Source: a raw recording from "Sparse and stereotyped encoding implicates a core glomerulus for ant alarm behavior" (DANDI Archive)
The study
The authors image odour-evoked calcium signals in the antennal lobe, the brain's first smell centre, of living clonal raider ants (Ooceraea biroi). They ask how alarm pheromones are represented across its glomeruli, and how alike this is between individuals. The collection also includes general odorants and a paraffin oil control.

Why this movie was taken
It is one of many trials, not chosen for what it shows, and may be uneventful. A transgenic worker, 92-99 days into adulthood, received the alarm pheromone 4-methyl-3-heptanone (12%) from 2.3 to 7.3 s. Olfactory sensory neurons express GCaMP6s (brighter when calcium rises); their axons end in the glomeruli. Right antennal lobe, two-photon; up is lateral, right is anterior, though the picture may be rotated or mirrored. Left panel: fluorescence, dim planes brightened. Right panel: rise over the first two volumes, black 0% or less to white +150%; falls are not shown, and tissue movement or depth drift can cause speckle, patches or bright edges. Each frame is a maximum projection of 8 of 33 planes (35-140 µm deep), so depth is lost. Sideways movement was corrected per plane; bleaching was not. 40 frames, about 1.2 s apart, 0 to 47.18 s; 0.385 µm per pixel.

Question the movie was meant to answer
Does fluorescence in the antennal lobe change around the odour pulse, and if so where, when and for how long?

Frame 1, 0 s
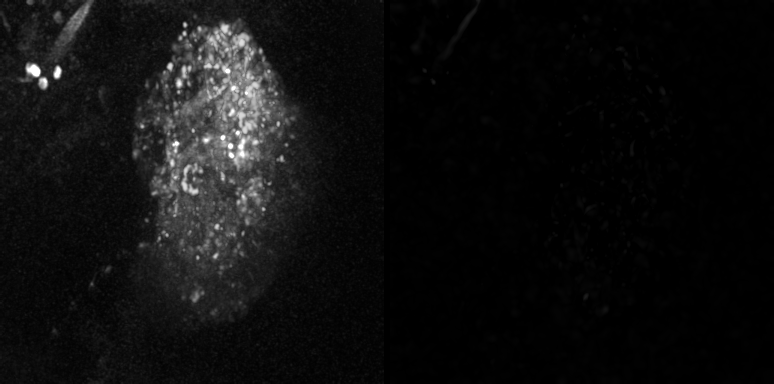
The antennal lobe of this worker is at rest, before the odour arrives, and its sensory axons are visible by the resting fluorescence of GCaMP6s. These axons come from olfactory sensory neurons in the antenna. In insects generally, each neuron expresses mainly one odorant receptor, and neurons sharing a receptor converge on the same glomerulus, where they synapse onto projection neurons and local interneurons. An odour therefore becomes a spatial pattern of active glomeruli. Clonal raider ants have about 500, an expansion thought to serve their chemical communication.

Axon terminals pack the elongated lobe with fine bright points and short curved outlines, probably clustered terminals and glomerular rims. With eight depths merged, single glomeruli are hard to separate, and some of the brightest spots may be autofluorescent rather than axonal.

The pulse of 4-methyl-3-heptanone will test which axons carry the alarm signal. Receptor binding should depolarise the matching neurons, and calcium entering their terminals would brighten GCaMP6s, reporting sensory input rather than projection neuron output. The change map is almost black, with only faint flecks, but this volume helps define the baseline, so that cannot rule out spontaneous activity.

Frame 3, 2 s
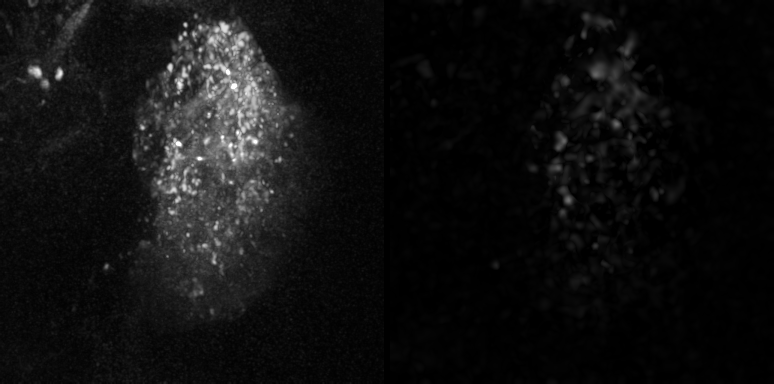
The brain has probably shifted in depth just as the pulse begins, so this volume cannot yet be read as an alarm response. The curved structure midway along the lobe, steady in the first two volumes, has faded while other puncta have sharpened. Bright bodies outside the lobe have dimmed too, and odour-driven axon activity would not explain that. Muscle contraction or haemolymph pumping could move the brain this way; whether the ant reacted to the odour is a guess.

The rises are faint and scattered through much of the lobe, as expected when terminals from another depth enter view. A smoother patch toward the lateral end might contain real calcium entry into sensory terminals, but it lies in the same displaced tissue. This volume falls at about 2.4 s, leaving little time for odour to reach the antenna and for slow GCaMP6s to brighten. A genuine response should persist or grow in glomerulus-sized patches.

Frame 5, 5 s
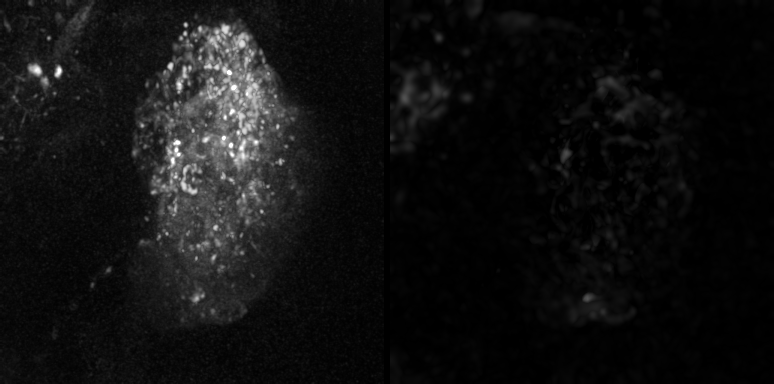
The brain has moved again while 4-methyl-3-heptanone is still flowing, and no clear alarm response stands out from that movement. The displacement held for one more volume. The curved structure midway along the lobe then returned, and the bead-like rises along the lobe's posterior edge mostly disappeared. Sensory axon calcium could fall this fast only with difficulty, because GCaMP6s decays slowly. The brain has probably moved back through its starting depth and beyond, since fine tissue outside the lobe on its posterior side now rises above baseline too.

The smoother lateral patch has also weakened despite continuing odour, so it now looks less like calcium entry. The best remaining candidate is a faint rise at the medial end of the lobe, hinted at one volume earlier and now stronger around a small bright spot. Terminals there may be receiving alarm-driven input, but the rise peaks along with the movement, so it needs to outlast it.

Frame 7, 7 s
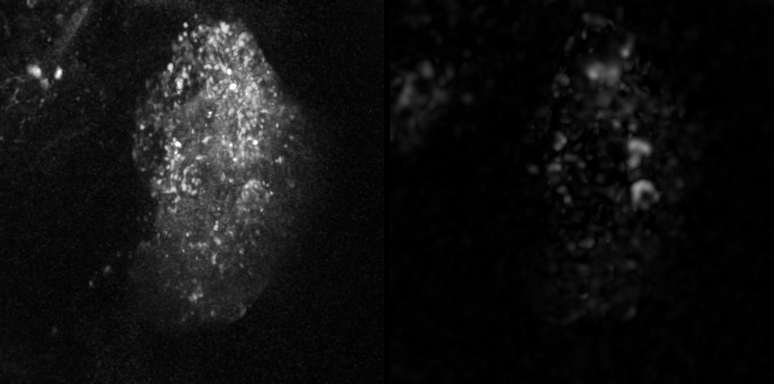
Sensory axons in two glomeruli now appear to be responding to 4-methyl-3-heptanone, near the end of the pulse. On the anterior side of the lobe, about midway along, a ring about 12 µm across, the size of a glomerulus, appeared one volume ago and its mean rise has since doubled to about 30%. A patch just lateral to it rose in step, to about 45%. Neither rose like this at 2 to 4 s, when the brain lay at a similar depth, so movement alone does not explain them.

The ring can also be made out in the raw fluorescence. It fits calcium entering receptor axon terminals around a glomerulus's rim, where these axons mostly end in honeybees. The delay of more than 3 s probably combines odour delivery and slow GCaMP6s; in other imaging of these ants, responses were typically not detected in the first five volumes (PMC11265976).

Movement continues, since beads along the posterior edge returned, but they did not grow as the ring did. The smooth lateral patch first seen at 2 s also came back, stronger and split into a blurry pair. It began before odour could act and nearly vanished at 5 s, so drift is its likelier cause. The medial rise has faded. Most of the lobe shows no comparable rise, which fits sparse coding, though the rises must still outlast the movement.

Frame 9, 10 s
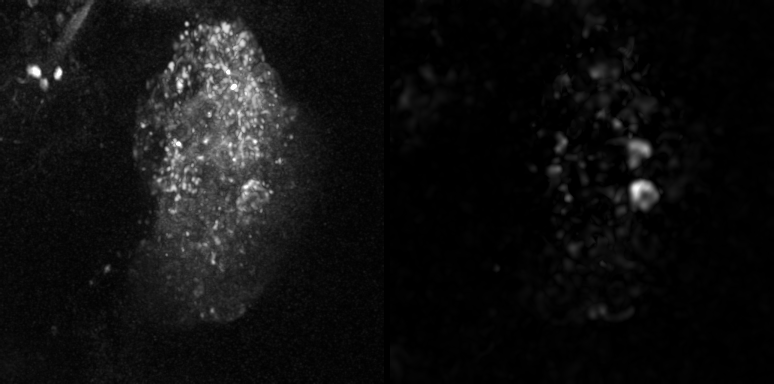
The sensory axons in the ring-shaped glomerulus are still gaining calcium, or holding it high, more than 2 s after the 4-methyl-3-heptanone valve closed. The ring brightened in each of the last two volumes, reaching a mean rise of about 53%, most strongly on its lateral-posterior side, and its darker core is partly filling in. Its granular outline is now plain in the raw fluorescence. The hooded patch just lateral to it has kept its shape and stayed near 48%, so it probably marks a second responding glomerulus.

The brain moved again, as the bright bodies outside the lobe regained strength and the rise in the tissue around them faded, yet these two signals persisted. That makes calcium entry the better reading. Odour lingering around the antenna, continued receptor firing and slow GCaMP6s decay could each sustain them.

The blurry lateral pair lost much of its signal within one volume and has not recovered, which fits movement rather than sensory input. The posterior beads have not grown.

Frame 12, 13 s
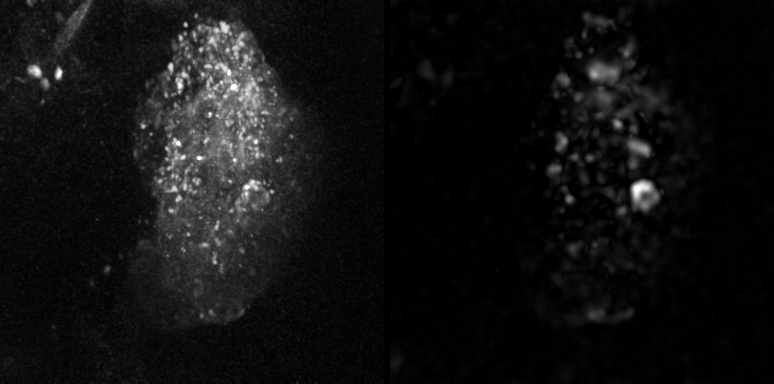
The ring glomerulus's sensory axons still hold high calcium about 6 s after the 4-methyl-3-heptanone valve closed. The ring's mean rise crept up from about 53% to 62% over three volumes while its raw fluorescence stayed level, so calcium is probably near a plateau, with depth drift adding a little. Its lateral-posterior side has reached the map's +150% ceiling, so any further brightening there would not show. Its darker core is still visible, so the earlier hint of filling in did not progress far. GCaMP6s decay alone should have dimmed the ring noticeably by now, so receptor neurons are probably still firing, driven by lingering odour or slow receptor deactivation.

The hooded glomerulus stayed bright until about 12 s, then lost most of its medial arm and some brightness in a single volume. Calcium clearance may have begun there, but such an abrupt, uneven loss also fits a depth shift.

The brain probably did shift, since the lobe's lateral tip and medial rim gained edge-like rises while the bright bodies outside dimmed. The blurry lateral pair has regrown steadily over these volumes. A slow response remains possible, but a haze spreading around it makes drift at least as likely.

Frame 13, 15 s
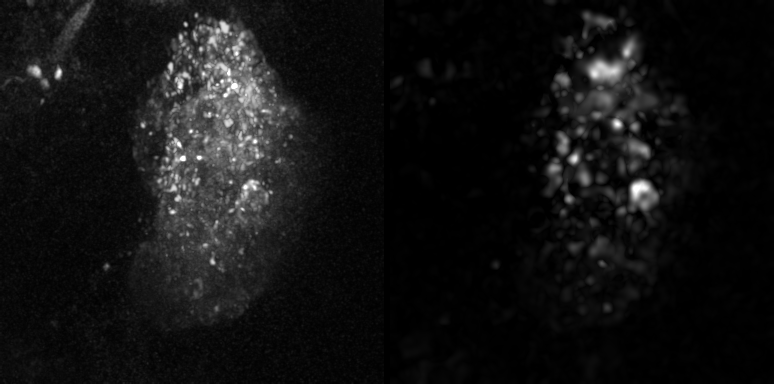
The ring glomerulus's sensory axons still show no loss of calcium about 7 s after the 4-methyl-3-heptanone valve closed. The ring's mean rise is the highest so far, about 66%, and it keeps its darker core and strongest lateral-posterior side, while its anterior side is unchanged. This favours a prolonged response in one receptor channel, though the latest gain coincides with a depth shift, so drift may contribute to its apparent strength.

The brain has shifted further in depth: the bright bodies outside the lobe dimmed again, the edge-like rise at the medial rim weakened, and scattered puncta rose together across the lateral half, including the previously stable posterior beads. Such widespread, bead-sized rises so late are more likely terminals entering the imaged depth than newly recruited receptor neurons.

The blurry lateral pair has nearly doubled its rise and joined into one patch. Slow sensory input there remains possible, but its growth alongside the shift favours drift. The hooded glomerulus is about as bright as before, but the rises spreading around it make its outline more diffuse, so its calcium cannot be followed cleanly here.

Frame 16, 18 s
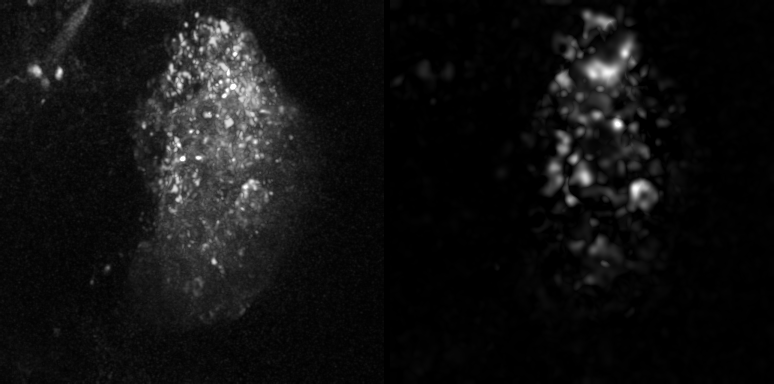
The sensory axons of the two best candidate glomeruli appear to be diverging, about 11 s after the 4-methyl-3-heptanone valve closed. The ring glomerulus has lost about a quarter of its mean rise over three volumes, from 66% to 49%, but its strong lateral-posterior side and darker core remain, so its terminals probably still hold raised calcium. The hooded glomerulus has lost about half, leaving a weak, broken patch, which fits calcium clearing sooner there, perhaps because its receptor neurons stop firing earlier.

Movement complicates that reading. Near 16 s the brain briefly shifted, giving the medial rim another one-volume, edge-like rise, and the hood stretched into a long arc toward the posterior side while its medial arm stayed weak. A change of outline like that suggests a different slice through the same tissue. Over these volumes the brain also drifted further from its starting depth, so neither decay time can be trusted yet.

The joined lateral patch has stayed bright and the posterior beads persist, one cluster beside them growing slightly. These late, sustained rises fit a lasting depth offset better than newly recruited alarm input.

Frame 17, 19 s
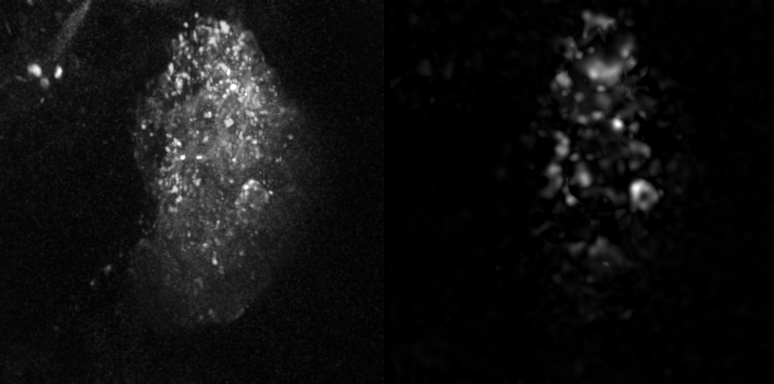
The ring glomerulus's sensory axons probably still hold raised calcium about 12 s after the 4-methyl-3-heptanone valve closed, because their signal survives another depth shift almost unchanged. The brain has moved partway back toward its starting depth: the bright bodies outside the lobe sharpened, while the joined lateral patch lost much of its rise in one volume and the posterior beads dimmed. Through this the ring kept its strong lateral-posterior side and darker core, and its anterior rim is if anything clearer.

That contrast strengthens the case for a prolonged response in one receptor channel and weakens the case for slow alarm input in the lateral patch. The depth offset I called lasting is at least partly reversible.

The hooded glomerulus is slightly more coherent again as tissue returns, though still weak. Some of its earlier fading was therefore probably defocus, but some calcium may really have cleared there.

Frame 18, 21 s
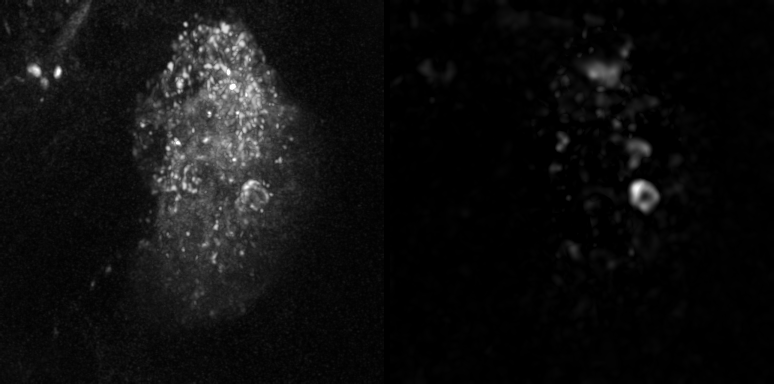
The sensory axons of both candidate glomeruli probably still carry raised calcium more than 13 s after the 4-methyl-3-heptanone valve closed. The brain has moved back nearer its starting depth: scattered rises across the lobe have mostly collapsed, the single bright spot lateral to the hood has faded, and the curved structure midway along is visible again in the raw fluorescence. Against this darker map the ring glomerulus keeps its full rim, dark core and strong lateral-posterior side. It brightened as other rises collapsed, to about 53%, the same as at 10 s, so drift cannot be its main source and its receptor input has probably changed little since then.

The hooded glomerulus has become clearer, with its medial arm back, as the surrounding rises fell. Part of its fading at 18 s was therefore defocus. It has recovered only to about 30%, from nearly 50% at 10 s, so some calcium has probably cleared there while the ring held.

The lateral patch has dimmed but survives, so some slow sensory input there is possible again. The bodies outside the lobe are still dimmer than at the start, so realignment is incomplete.

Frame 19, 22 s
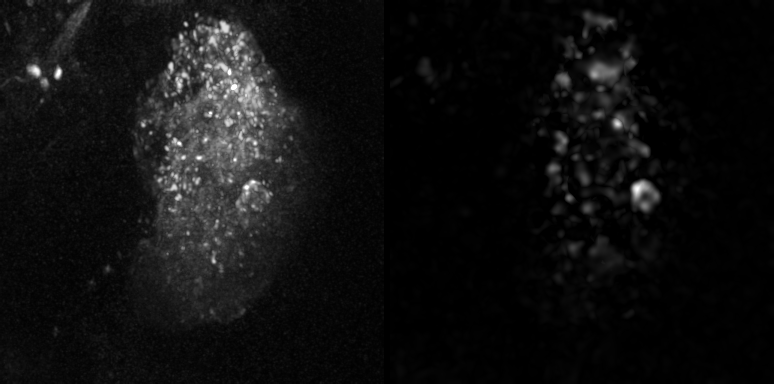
The sensory axons of the ring glomerulus probably still hold raised calcium about 15 s after the 4-methyl-3-heptanone valve closed, although the brain has slipped in depth again. Its lateral-posterior side remains the strongest rise in the lobe. The anterior rim dimmed and the darker core partly filled within one volume, which fits a slightly different slice through the same glomerulus better than calcium clearing.

The shift is plain elsewhere: the curved structure midway along the lobe has gone from the raw fluorescence, the single bright spot near mid-lobe has returned, and bead-sized rises have reappeared along much of the lobe and at its lateral tip. The realignment I described at 21 s therefore lasted only briefly.

The hooded glomerulus has again lost its medial arm, leaving a faint oblique streak, so its visibility depends on depth and its calcium cannot be followed here. The lateral patch barely changed despite the shift, which slightly favours some real input there.

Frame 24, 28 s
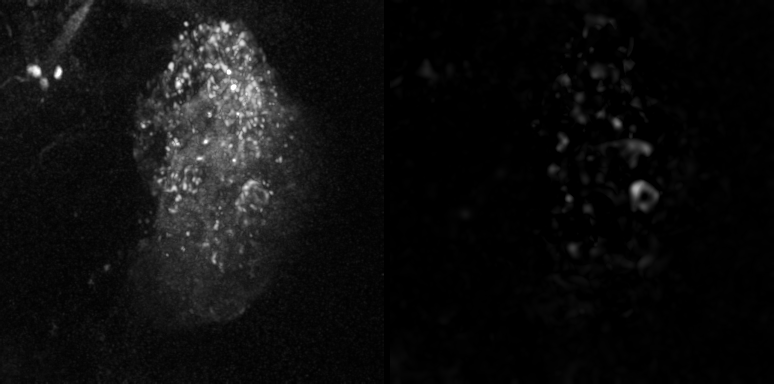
The sensory axons of the ring glomerulus probably still hold some raised calcium about 20 s after the 4-methyl-3-heptanone valve closed, though their signal is weakening. The ring's lateral-posterior side has lost its former peak and its dark core has reopened. The decline is gradual, which fits receptor firing tapering off and calcium being cleared, although depth shift and bleaching could also contribute.

The brain stayed displaced until about 27 s, with a one-volume edge at the medial rim near 25 s, then moved back toward its starting depth. In that last volume the single bright spot and most bead-sized rises collapsed together, while the ring remained and the hooded glomerulus regained its medial arm. The hood's second recovery on realignment supports a weak but lasting response there too.

The lateral patch brightened briefly, then nearly vanished by 27 s, before the wider realignment. I gave its steadiness at 22 s too much weight; local drift is now the likelier cause.

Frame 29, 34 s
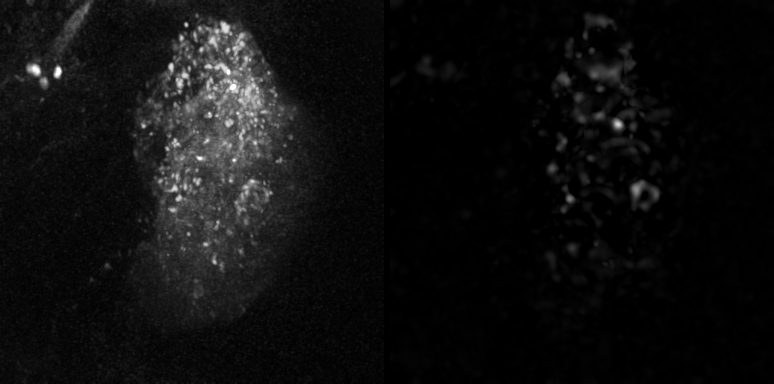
The sensory axons of the ring glomerulus are slowly losing calcium but probably still hold some about 26 s after the 4-methyl-3-heptanone valve closed. The brain kept alternating between displaced and near-starting depths, which allows roughly matched comparisons. The ring is dimmer at 34 s than at 29 s, both displaced, and dimmer at 33 s than at 28 s, both closer to the start. Falling at both depths, it probably reflects receptor firing tapering off and calcium being cleared, although bleaching may contribute.

The best realignment came at 33 s, when the beads, single bright spot and lateral patch nearly disappeared together while the ring remained as a clean rim around a dark core. This is the strongest evidence yet that its signal is not drift. The hooded glomerulus survived only as a faint streak, weaker than at 28 s, so its smaller response is probably fading too.

One volume later the patch and spot returned with the displacement, so drift explains most of the lateral patch.

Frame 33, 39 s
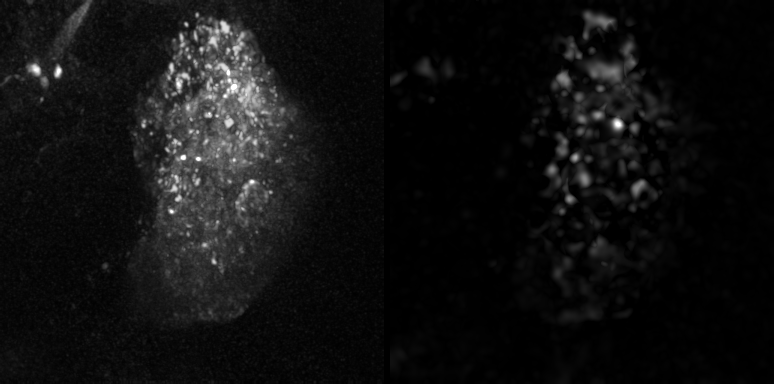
The sensory axons of the ring glomerulus probably hold little raised calcium about 31 s after the 4-methyl-3-heptanone valve closed, and the slow decline goes on. The ring's mean rise stayed near 25% until 36 s, then fell to about 18% over two volumes. Its anterior and medial rim lost more than half of their signal, while the lateral and posterior sides changed less and the dark core stayed open. In the raw fluorescence the ring is now almost back to its resting level relative to the rest of the lobe, which fits receptor firing having largely tapered off.

Depth shift still distorts the ring's outline. The rim began to dim as the brain moved slightly toward its starting depth and dimmed further as it moved away again, so movement in one direction does not explain the whole loss. In the last volume the single bright spot and the posterior beads strengthened and new puncta appeared across the lobe. The edge-like rise at the medial rim, present in the last two volumes, also points to movement.

The faint arc just lateral to the ring is now mixed with new rises beside it, so no hooded-glomerulus response can be followed here. The lateral patch only fluctuated, giving no sign of new alarm input.

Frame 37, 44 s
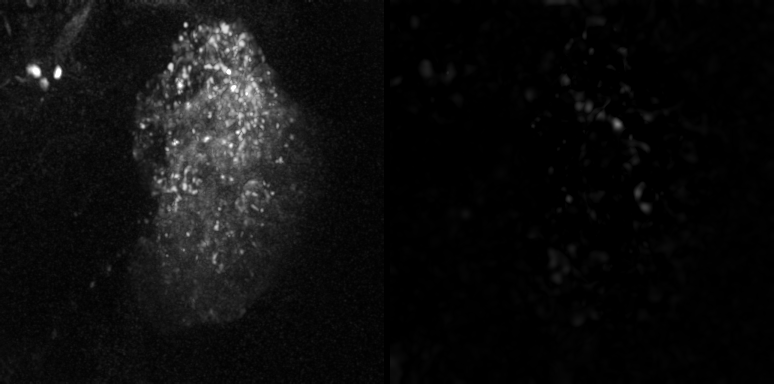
The ring glomerulus's sensory axons retain at most a small calcium rise about 36 s after the 4-methyl-3-heptanone valve closed. From 39 to 42 s the brain stayed displaced at nearly the same depth, and the ring still weakened, from about 18% to 14%, with its strong lateral-posterior side losing about a third. A fall without much movement is good evidence of real calcium clearance. At 44 s the brain moved back close to its starting depth: the bodies outside the lobe and the curved structure midway along sharpened, while the lateral patch and most beads collapsed. The ring broke into two weak pieces, on its posterior and medial sides, whereas the 33 s realignment left a cleaner rim.

At these closely matched depths near the start, the ring's mean rise was about 27% at 28 s, 17% at 33 s and 6% at 44 s. That steady loss, halving about every 7 s, fits receptor firing tapering off, though bleaching and a slightly different slice could contribute. A faint streak remains near the hooded glomerulus, too weak to call a response. No new glomerulus was recruited.

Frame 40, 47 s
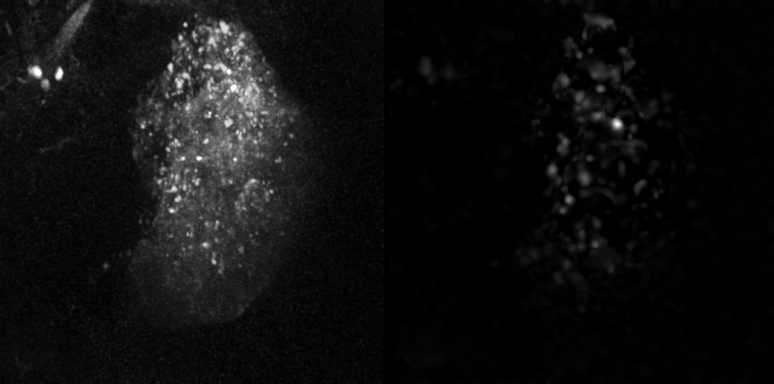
The ring glomerulus's sensory axons end the recording with no calcium rise that can be told from movement, about 40 s after the 4-methyl-3-heptanone valve closed. The brain left its near-starting depth at 45 s, when the lateral patch and scattered beads returned together and the ring regained much of its rim. That rebound reached only about 11%, against about 30% when the brain lay at a similar depth at 29 s, so the loss of calcium since then is real. Over the next two volumes the ring shrank to a weak piece on its lateral-posterior side, while the single bright spot and posterior beads strengthened. Its mean rise, about 5%, is now no higher than in other parts of the lobe, and its raw fluorescence has fallen to its resting level or slightly below, relative to the rest of the lobe. Progressing depth shift explains the last changes of outline better than renewed and then failing receptor firing.

Overall, this trial supports a sparse, slow and prolonged response in the ring glomerulus, appearing late in the pulse and fading over tens of seconds. The hooded glomerulus remains a weaker candidate, and the exact end of either response cannot be fixed. The widespread late rises are probably movement, not new alarm input.

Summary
Olfactory sensory neurons in the ant's antenna send axons to the antennal lobe; in insects generally, those sharing a receptor converge on one glomerulus. GCaMP6s in these axons reports calcium entering with sensory input, not the lobe's output. At 0 s the lobe was at rest. 4-methyl-3-heptanone flowed from 2.3 to 7.3 s, but early rises mostly tracked brain movement. Near 6 s, axons in one ring-shaped glomerulus on the anterior side, about midway along, began gaining calcium, and a hooded patch just lateral to it rose in step. Both were near 50% at 10 s. The ring stayed high to about 21 s. When the brain lay nearer its starting depth, its mean rise was about 53% at 21 s, 27% at 28 s, 17% at 33 s and 6% at 44 s, halving about every 7 s, probably as receptor firing tapered and calcium cleared. The hood faded sooner and was later visible mainly near the starting depth. Repeated depth shifts probably produced most other rises, including the lateral patch, posterior beads and single bright spot.

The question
The movie answers partly. Fluorescence did change around the pulse: the ring glomerulus rose from about 6 s, was strong at 10 s, and outlasted the odour by at least 25 s. The frames at 10, 21 and 28 s show it, and it stayed a clean rim at 33 s when most movement-linked rises collapsed. By about 40 s it was hard to tell from movement. The hooded patch, clearest at 10 s and seen again at 21 and 28 s, is a probable second responder. Most of the lobe showed no convincing response, which fits other work in this ant, where only a few of about 500 glomeruli answered alarm pheromones (PMC11265976). In a second trial of the same odour under the same subject id, a matching ring lit up, peaking near 50% at 10 s; the hood did not clearly recur. A paraffin oil trial under that id showed no comparable glomerulus-sized rise, though its lobe looks different, so it is an imperfect control. Duration is uncertain because depth drift and bleaching alter the late signal, the map hides falls, and its ceiling clipped the ring's brightest side from about 10 to 19 s. Merged depths could hide other glomeruli.

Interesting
1. The ring's calcium outlasted the odour by tens of seconds, longer than GCaMP6s decay alone should allow. In the second trial it halved within about 5 s of its peak, so duration varies. Receptor neurons may keep firing, or odour may linger; in moths, sustained firing after a pulse has been linked to odour sticking to the sensilla or to persistent receptor opening (PMC11449909). I am fairly confident the calcium persists, but not why. Antennal recordings with a photoionisation detector measuring the odour, plus shorter pulses, would separate these.

2. The ring kept a dark core through much of its response, and so did the matching ring in the second trial. Receptor axons may end mainly in the rim, as in honeybees, leaving the core to other neurons. Confidence is moderate, since a projection or slice could create a core. Unmerged planes, or antibody staining of GCaMP with a synaptic marker, would test this.

3. The brain first shifted near odour onset, then kept moving until the end. It could reflect behavioural arousal, muscle contraction or haemolymph pumping. A link to the odour is doubtful: the brain also moved during the oil trial, and before the odour in the second alarm trial. Longer baselines, more oil trials and simultaneous video of the ant would test it.

